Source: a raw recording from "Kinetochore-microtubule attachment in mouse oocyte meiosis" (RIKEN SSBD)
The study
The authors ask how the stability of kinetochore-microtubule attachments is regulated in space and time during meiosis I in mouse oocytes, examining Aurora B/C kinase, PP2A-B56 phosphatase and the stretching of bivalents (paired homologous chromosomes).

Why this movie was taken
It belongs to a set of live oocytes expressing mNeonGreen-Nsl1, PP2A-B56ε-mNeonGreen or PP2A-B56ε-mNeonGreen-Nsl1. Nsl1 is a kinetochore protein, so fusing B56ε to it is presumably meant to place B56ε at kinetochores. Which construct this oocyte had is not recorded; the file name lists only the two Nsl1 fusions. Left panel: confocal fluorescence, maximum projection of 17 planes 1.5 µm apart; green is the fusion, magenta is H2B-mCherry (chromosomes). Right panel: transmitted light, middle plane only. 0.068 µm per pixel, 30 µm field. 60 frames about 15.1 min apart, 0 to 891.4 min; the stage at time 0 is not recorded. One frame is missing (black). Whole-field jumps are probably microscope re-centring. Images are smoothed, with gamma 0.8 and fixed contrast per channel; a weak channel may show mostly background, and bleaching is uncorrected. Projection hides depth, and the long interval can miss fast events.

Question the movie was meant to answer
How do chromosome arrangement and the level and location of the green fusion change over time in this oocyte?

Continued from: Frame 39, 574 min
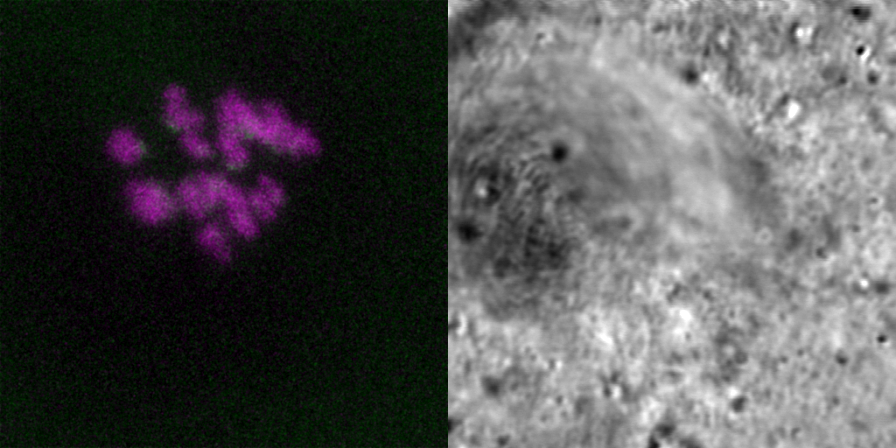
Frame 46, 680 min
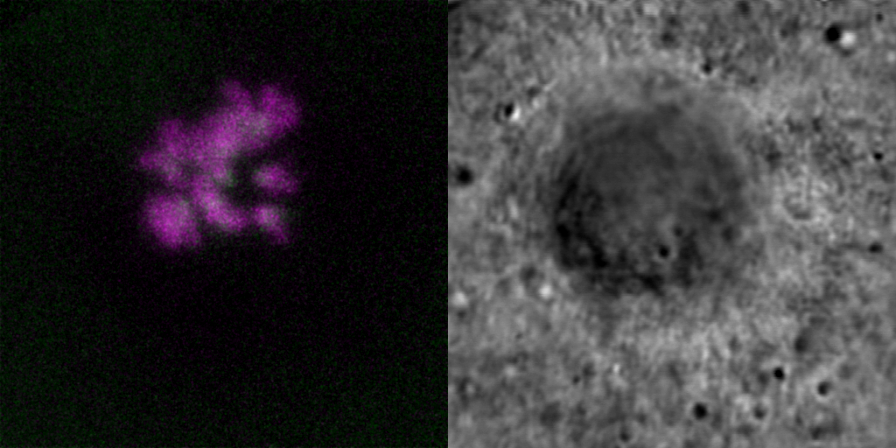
The egg's dyads gather slowly but reach no stable order, so the oocyte still appears to be assembling its meiosis II spindle. The set shrinks from about 14 by 12 µm to 11 by 11 µm, while its layout keeps changing: the two groups of 574 min mix by 589 min, loose rows form by 604 min, a compact oblique mass by 650 min, and now a C-shape around a gap. Attachments are probably still being exchanged.

The round, dark domain in transmitted light is probably the oil droplet lying out of focus, not a spindle: it is about the droplet's size, drifts about 4 µm relative to the dyads during this interval, and resembles the droplet when it was last seen defocused. A sibling's meiosis II spindle is instead a pale, finely streaked area. No spindle can therefore be read from transmitted light here, and its orientation stays unknown.

Fusion spots persist and several line the gap, with H2B lobes pointing outward. In mouse oocytes, near-terminal centromeres often face inward with arms outside, so these are probably kinetochores or centromeres. Fusion signal on the dyads has roughly doubled over the local haze since 574 min, so it is probably reloading, on chromosome bodies as well as at the spots. Nothing suggests sister separation or a rebuilt nucleus.

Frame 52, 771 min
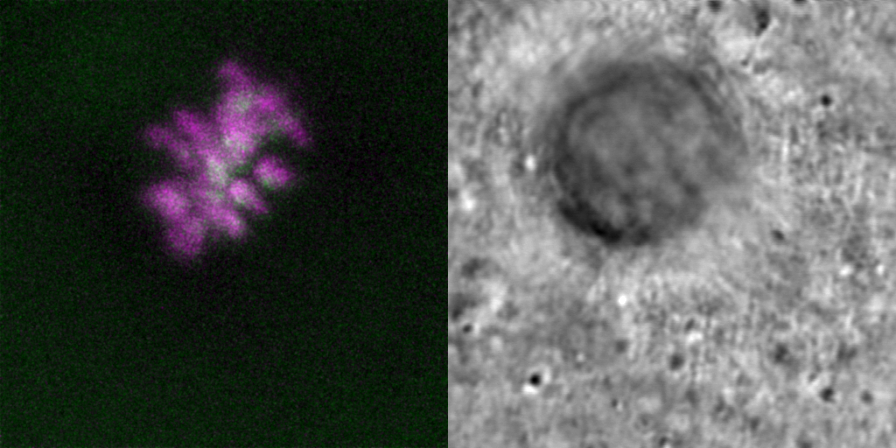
The egg's dyads are lining up into a loose band, the best sign yet of a bipolar meiosis II spindle. Their layout still changed from frame to frame through 725 min, but from 740 min they keep an oblique band of about 13 by 8–9 µm, with many H2B lobes pointing outward across it. Spindle tilt could have revealed an existing plate. By 771 min the lobes are slightly more splayed, so the plate is not tight, and no two sets suggest sister separation.

The fusion is brightest along the band's midline, between the lobes, but it also covers the lobes themselves: across the band it is only about a tenth narrower than H2B. A midline maximum fits centromeres at the equator with arms outside: sister arms lose cohesion at anaphase I but stay joined near centromeres, where shugoshin and PP2A-B56 remain in metaphase II [PMC12357305]. Signal on the dyads above the local haze is higher than at 680 min, about 40 units against 28, while H2B rises much less, so more fusion has probably loaded, although packing of the dyads adds some of the increase.

The out-of-focus oil droplet drifts roughly 3–4 µm against the dyads, and its rim sharpens; it says nothing about the spindle.

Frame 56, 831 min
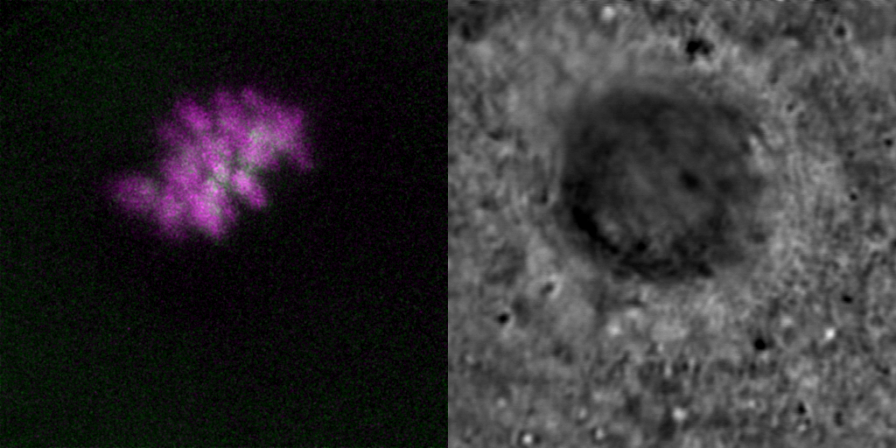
The egg holds its dyads in a meiosis II plate, now a clearer one. The 8–9 µm wide band narrows to roughly 6 µm by 786 min, stays narrow through 816 min with H2B arms projecting from both sides, then widens to about 8 µm at 831 min. Its length stays near 14 µm, so a bipolar spindle is probably maintaining alignment while tilt changes how edge-on we see the plate. A dyad lying off one side rejoins, reappears apart at 801 min, then rejoins again, so some movement of individual dyads is also possible. The plate also turns by about 25–30°, mostly by 816 min; either the spindle or the whole egg could have rotated.

The brightest fusion signal stays along the midline as the plate turns, strengthening the centromere reading. Measured above the local haze, signal on the dyads has nearly levelled off since 771 min, so loading has probably slowed. No sister sets separate, consistent with the metaphase II arrest known in unfertilised mouse eggs.

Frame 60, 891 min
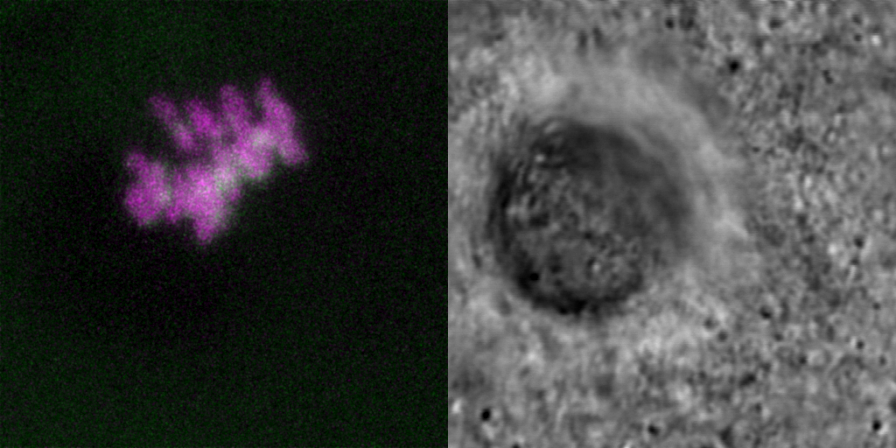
The egg ends the recording still holding its dyads in a meiosis II plate, with no sister sets separating, as expected in metaphase II arrest. The band stays about 13–14 µm long, but its edges are active: one dyad hangs off one side at 861 min and another juts from one end at 876 min, and both are back with the band by the next frame. Microtubule attachments probably keep correcting their positions. By 891 min H2B arms splay as separate fingers, especially from one face, while the strongest fusion signal follows the midline, so centromeres probably remain at the equator.

Fusion on the dyads holds the level it had at 831 min and still extends over the arms. Two sibling oocytes that also formed a midzone body show the same spread over chromosomes in meiosis II, whereas a third keeps its fusion almost wholly in kinetochore spots. This links the present oocyte to a B56ε-type pattern, without proving the construct. The out-of-focus oil droplet moves about 5 µm relative to the dyads, while the plate stays together.

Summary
After meiotic resumption, the oocyte must attach paired homologues to opposite spindle poles, separate them, and then hold the egg's chromosomes for meiosis II. The germinal vesicle broke down at 30–45 min, the nucleolus vanished and chromatin collapsed into one mass. By 106–121 min bivalents had separated and shortened, and through 212 min they moved individually within a set about 20 µm wide. Probably as a bipolar spindle formed, they hinted at a shared axis at 181 min, held it firmly from 227 min and gathered into a loose belt by 287 min. They never made a tight plate by 423 min. Homologues began separating by 438 min, about 6.5 h after breakdown, and formed two sets by 453 min; the view changed then, but H2B totals, steady and then halved, support the same oocyte. The retained set stayed condensed, scattered again by 529–544 min, regathered by 574 min, and formed a meiosis II plate from about 740 min. The plate persisted to 891 min without visible sister separation, as expected of metaphase II arrest. Microtubules were never seen, so their role is inferred.

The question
The movie answers most of this. Chromosome arrangement is followed well: scattered at 166 min, aligned but staggered at 378 min, two sets at 453 min, and a plate at 891 min. The fusion's location is also clear. It was excluded from the nucleus at 0–15 min, reached chromatin after breakdown, gave faint kinetochore spots from 91–106 min and about 45 by 136 min, formed convincing pairs by 378 min, gathered at the midzone at 438–529 min, then spread over the meiosis II dyads, brightest along the plate's midline. Its relative level can be followed above the local haze: spots strengthened about fourfold from 106 to 378 min and levelled off, kinetochore signal was largely lost at anaphase, and signal on the dyads rose about threefold from 574 to 831 min, then held. Absolute amounts remain unknown because illumination varies and bleaching is uncorrected. The construct remains unidentified, so phosphatase effects cannot be assigned.

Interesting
1. The fusion behaves unlike three sibling oocytes before anaphase: they carry spots inside the intact nucleus, while here it is excluded and loads onto kinetochores gradually over about five hours. BubR1 and PP2A-B56 are known to accumulate at mouse oocyte kinetochores in meiosis I [PMC7072534], so B56ε without Nsl1 may be the better fit; low expression of B56ε-Nsl1 could look similar. Recover the injection record, or compare the three constructs at matched expression.

2. At anaphase the fusion becomes at least three times brighter at the midzone than it was at kinetochores, and it also coats the chromosome bodies. Two siblings do both; a third has little signal on chromosome bodies and none between its sets just after they part, so both features probably follow B56ε rather than Nsl1. KIF4A, a B56 partner on chromosomes and the central spindle [PMC12357305], is a candidate. A B56ε mutant that cannot bind LxxIxE motifs should lose both.

3. Bivalents aligned their axes before congressing, and the oocyte entered anaphase from a loose arrangement, with no laggard visible at 453 min. The two siblings with midzone bodies divided about two hours earlier, with outlying or trailing chromosomes, as excess kinetochore phosphatase might cause; with one oocyte each this is only a lead. Test with tubulin, Mad2 imaging and chromosome counts in the eggs.

